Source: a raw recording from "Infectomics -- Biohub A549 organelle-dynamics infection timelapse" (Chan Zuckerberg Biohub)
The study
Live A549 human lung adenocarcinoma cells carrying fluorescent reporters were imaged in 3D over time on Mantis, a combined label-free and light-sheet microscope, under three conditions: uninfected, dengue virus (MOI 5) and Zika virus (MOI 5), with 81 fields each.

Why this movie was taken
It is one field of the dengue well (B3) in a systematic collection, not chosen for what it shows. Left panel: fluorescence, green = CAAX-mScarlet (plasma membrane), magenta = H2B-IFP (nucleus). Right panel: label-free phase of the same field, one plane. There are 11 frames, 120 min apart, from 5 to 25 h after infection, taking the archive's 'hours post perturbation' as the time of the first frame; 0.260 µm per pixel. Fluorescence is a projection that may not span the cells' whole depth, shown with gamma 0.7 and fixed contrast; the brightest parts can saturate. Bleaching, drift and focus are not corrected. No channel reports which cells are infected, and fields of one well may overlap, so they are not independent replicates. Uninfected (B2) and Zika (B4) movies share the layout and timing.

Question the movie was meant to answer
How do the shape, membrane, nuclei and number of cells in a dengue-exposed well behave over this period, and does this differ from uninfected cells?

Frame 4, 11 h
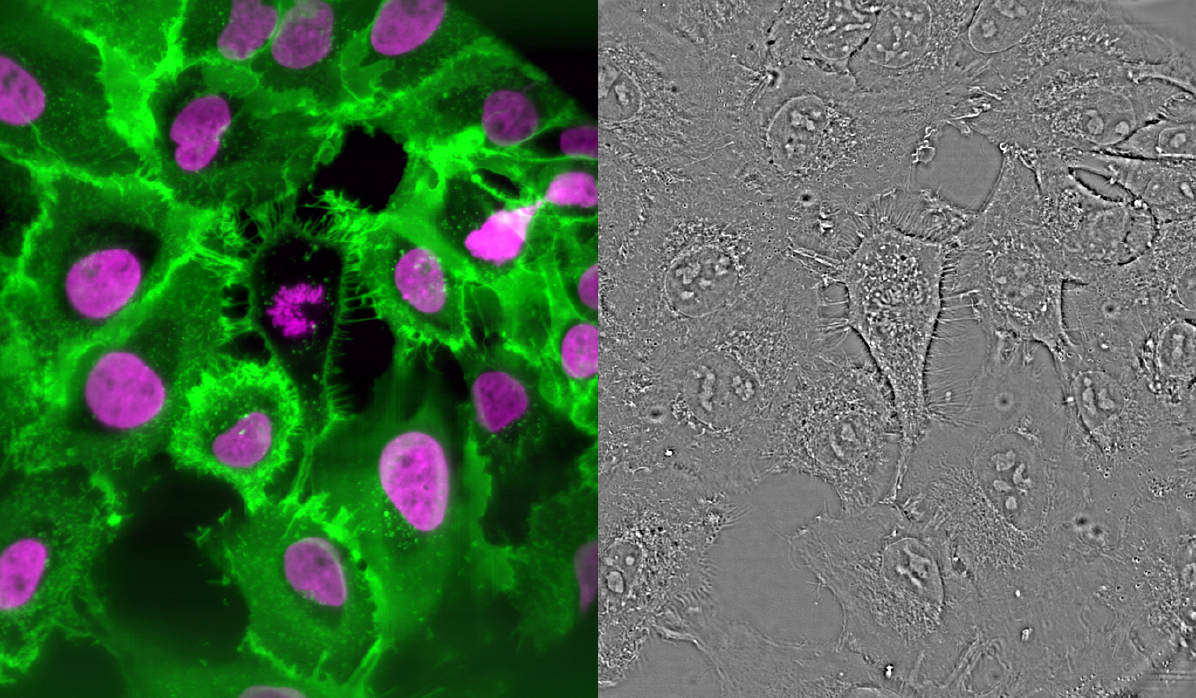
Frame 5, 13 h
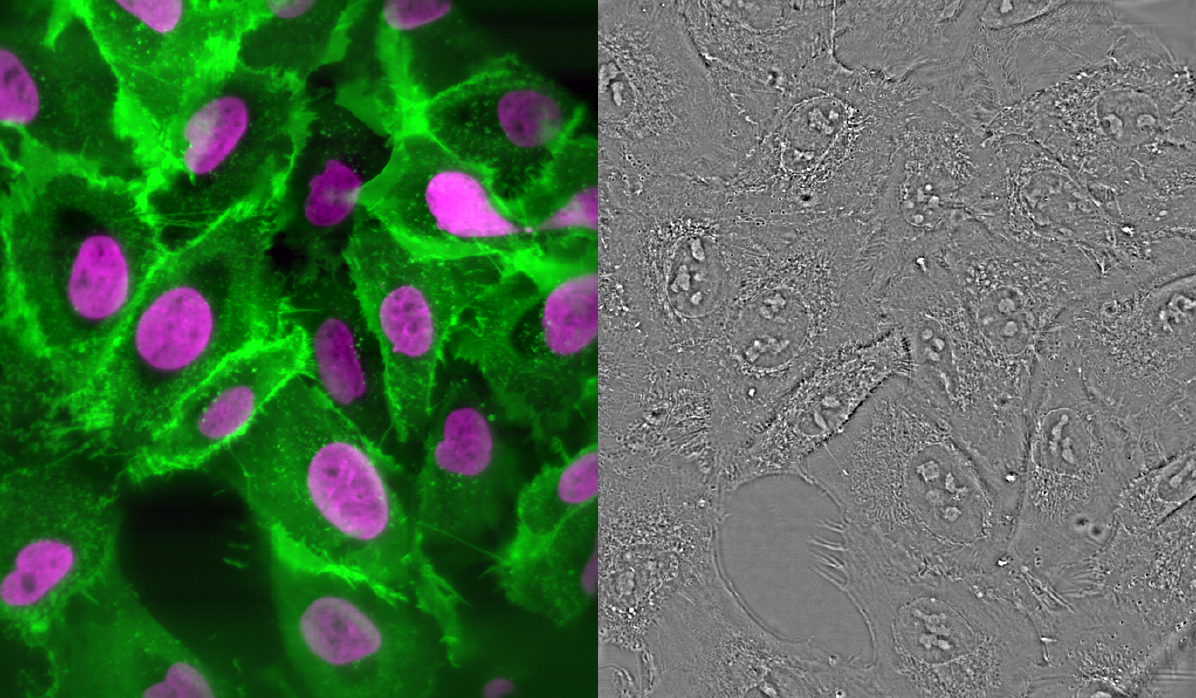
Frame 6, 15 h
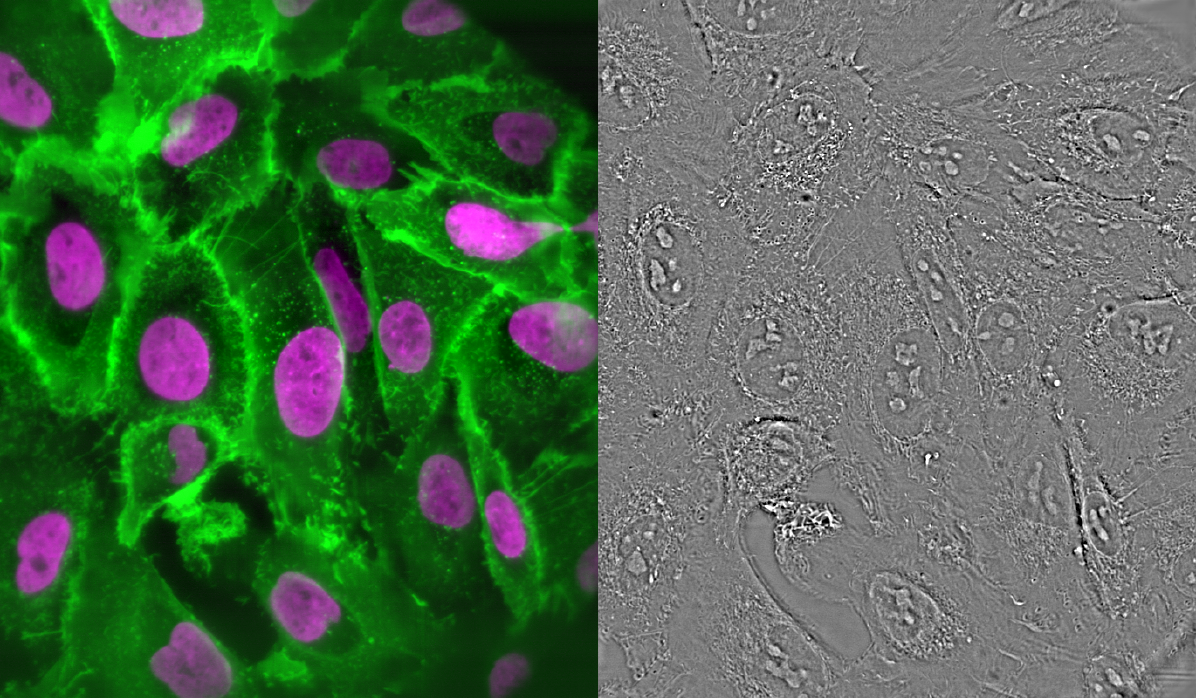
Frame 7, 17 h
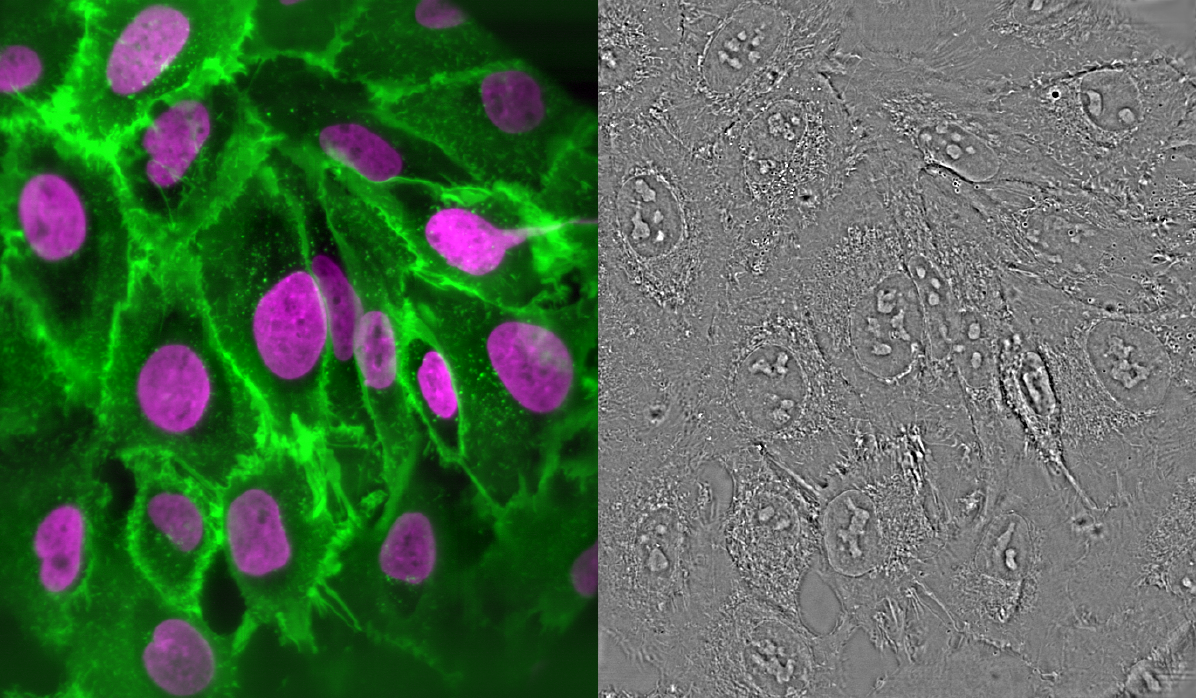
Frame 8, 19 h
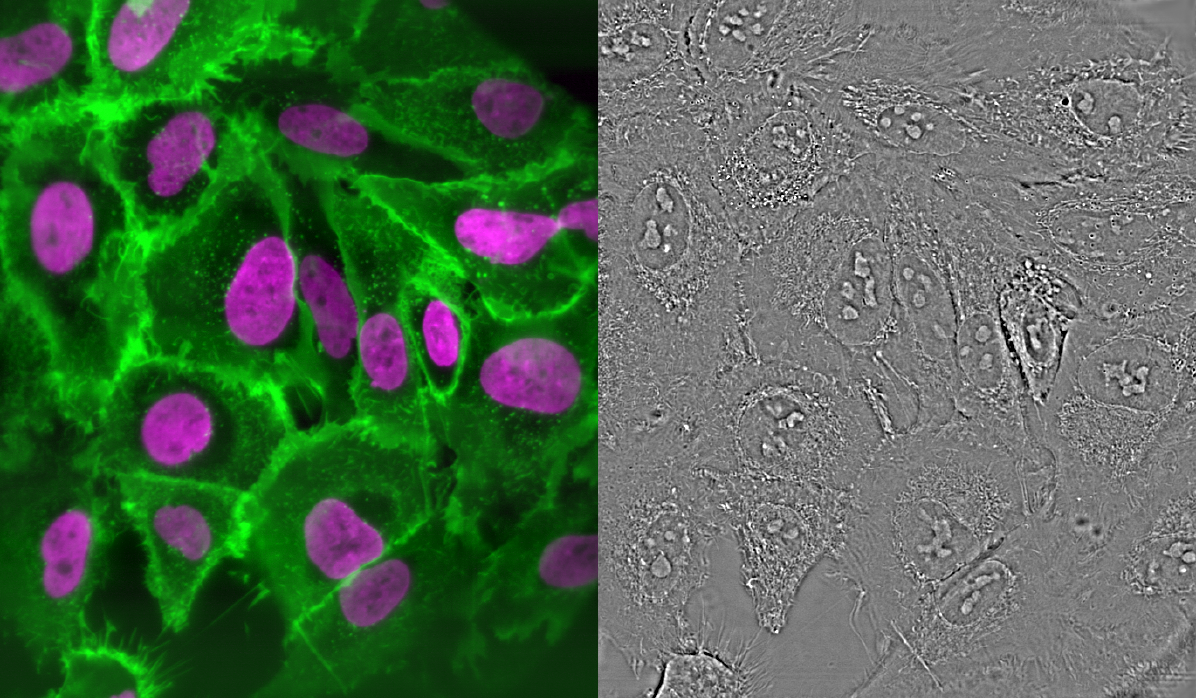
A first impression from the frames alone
A chromatin-bridged sister pair stretches, draws back together, apparently shares one cell, then dies within one interval. The frames show two very bright nuclei touching at a point (11 h), pulled into teardrops joined by a knot or strand (13-17 h), joined by a short tapered neck (19 h), and replaced by a granular body with H2B fragments at 23 h. The notes' overlapping field puts the two nuclei about 18 µm apart at 21 h, with no membrane between them. Persistent bridges are known to delay abscission and load nuclei mechanically. The unusual part is the order: long stretch, recoil without visible loss of the link, probable late regression to one binucleate cell, then abrupt collapse. Inference: regression, or tension-induced DNA damage, may have triggered or primed death, with dengue as a possible second hit. Against a simple viral account, this cell carried a visible division fault for about 10 h beforehand.

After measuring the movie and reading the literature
Stretched sister nuclei reunite, then their cell dies
In one cell pair, two apparent sister nuclei tethered by a thread of chromatin were pulled far apart, came back together in what looks like one shared cell and were destroyed by 23 h, when some other cells in the virus-treated wells were also breaking down.

Not tested, for want of z-stacks, markers and finer timing: whether the thread was continuous, whether a septum remained, whether this cell was infected, and what killed it. What follows is one cell pair (n = 1), absent from 4 of 4 non-overlapping movies opened.

When a cell divides with some DNA caught between its daughters, the two nuclei stay tied by a chromatin bridge. The first reader saw such a pair at the edge of the main movie. An overlapping field of the same dengue well shows the whole pair.

At 9 h one bright nucleus occupies the site; at 11 h there are two, joined at a point. The division is inferred. The centres move from 20 µm to at least 44 µm apart by 17 h, with teardrop nuclei and fine tails pointing at each other, and return to 25 µm at 19 h and 18 µm at 21 h. At 23 h one granular body with a few H2B specks stands there.

Two details change the first account. At 15 h about 1.8 µm of the thread is scarcely above background, and at 17 h the middle is very faint: it thinned, broke, or left the projected depth. And a membrane line crosses the neck at 19 h, but at 21 h no line is detected between the nuclei and one outline surrounds both, though a faint partial line remains below them. This fits late regression of the furrow. Two overlapping cells remain possible, since a projection can hide an oblique septum.

The death needs no special cause from the bridge. A phase-texture measure finds no large disrupted bodies in 6 of 6 movies up to 21 h. At 23-25 h there are 4 in the two overlapping dengue fields, this cell included, 2 in Zika, 1 in another dengue field and 0 in two uninfected fields. The measure is not specific for death: only one of the three dengue neighbours shows nuclear fragments. An uninfected touching pair lives to 25 h, while a Zika cell with a stretched bilobed nucleus dies, so a link between odd nuclei and death is not excluded. With one well per condition, the virus as cause is also untested.

The record has no paper. The main biology is established: H2B imaging has shown bridges ending in furrow regression and binucleation 4.6-12.0 h after anaphase (PMC3343085), and bridged nuclei under tension (PMC12528419). What is left as new is a single instance of stretch, return and collapse in a virus-treated well. The decisive step is a survival count of bridged against ordinary cells across all fields, with the raw z-stack at 15-21 h.

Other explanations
1. Two separate daughters that overlap in depth at 21 h, after a bridge already broken at about 15 h. About 25%. For: the H2B gap at 15 h, the faint partial line at 21 h, and CAAX contrast that could miss an oblique membrane. Against: fine tails pointing at each other at 17 h, the clear 19 h line gone by 21 h, one outline, and both nuclei lost within one interval.
2. Re-fusion of separated sisters after the bridge broke. About 5%. It cannot be told from regression here.
3. Bridge tension, DNA damage or binucleation triggered the death, perhaps together with virus. About 25%. For: the order of events (1 cell), and the Zika cell with a stretched bilobed nucleus that also died. Against: other cells without a visible bridge break down in the same two frames, the one uninfected touching pair survives, no damage marker. Odd nuclei died in 2 of 2 virus-well cases and 0 of 1 uninfected case, too few and confounded with virus; cases were picked by eye.
4. One nucleus deformed by a constriction, without division. Under 5%. Against: two rounded nuclei of differing size, a knot at the division plane, a net gain of one nucleus from 9 to 11 h.
5. Artefact of stitching, bleaching or drift. Under 3% for the stretch, return and collapse, which are visible without stitching in 5008 while neighbours keep their nuclei. Projection is a separate limit: it could produce the 15 h gap, the apparent union at 21 h, and part of the H2B loss at 23 h if the rounded body left the projected depth. The phase panel shows the collapse independently.

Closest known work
PMC3343085 (opened at passages), the nearest: H2B-GFP live imaging of human mammary epithelial cells. Unbroken chromatin bridges end in furrow regression and binucleation 4.6-12.0 h after anaphase; nuclear strings are still visible at 21.3 h. Same: bridge, long persistence, late regression. Differs: cell type, telomere or bleomycin cause, no virus; the passages read do not report the binucleate cell's sudden death. Left as new: only one instance of a large stretch and return followed by collapse in a virus-treated well, cause untested.
PMC12528419 (opened at passages): bridged daughter nuclei are under tension and distorted along the bridge; it discusses disappearance of actin patches after bridge resolution or furrow regression. Differs: no death or virus in the passages read.
PMC12217976 (opened at passages): irresolvable bridges lead to furrow regression with binucleation, or to rupture.
PMC7347108 (abstract opening only): actomyosin force breaks bridges.
PMC8699595 and PMC5192180 (abstracts only): abscission checkpoint and binucleate outcome.
PMC3966871 and PMC9640912 (titles and openings only): dengue in A549 cells, and live dengue imaging. The one dengue-mitosis search returned no dengue paper on chromatin bridges.

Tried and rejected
Automatic template matching to find overlapping fields gave only weak peaks and was replaced by a direct shift search. A check looped over every folder in the sandbox, including one (other8) never opened through the tool; nothing from it is used. A first, permissive death detector flagged too much ordinary texture and was replaced by a stricter one, which finds the known dead body (506 µm² at 23 h in the main movie); its thresholds were set after seeing the movies. It also flags rounded or dividing cells below 300 µm². The automatic split at 21 h missed the notch, so its separate nuclear intensities (112/123) are not used. An apparent fall in the pair's total H2B (290 to 235, 19 to 21 h) may come from projection and overlap and is not read as DNA loss. I considered that the nucleus beside the dead body at 23 h was a surviving sister and rejected it: it fits the neighbour seen at 21 h.

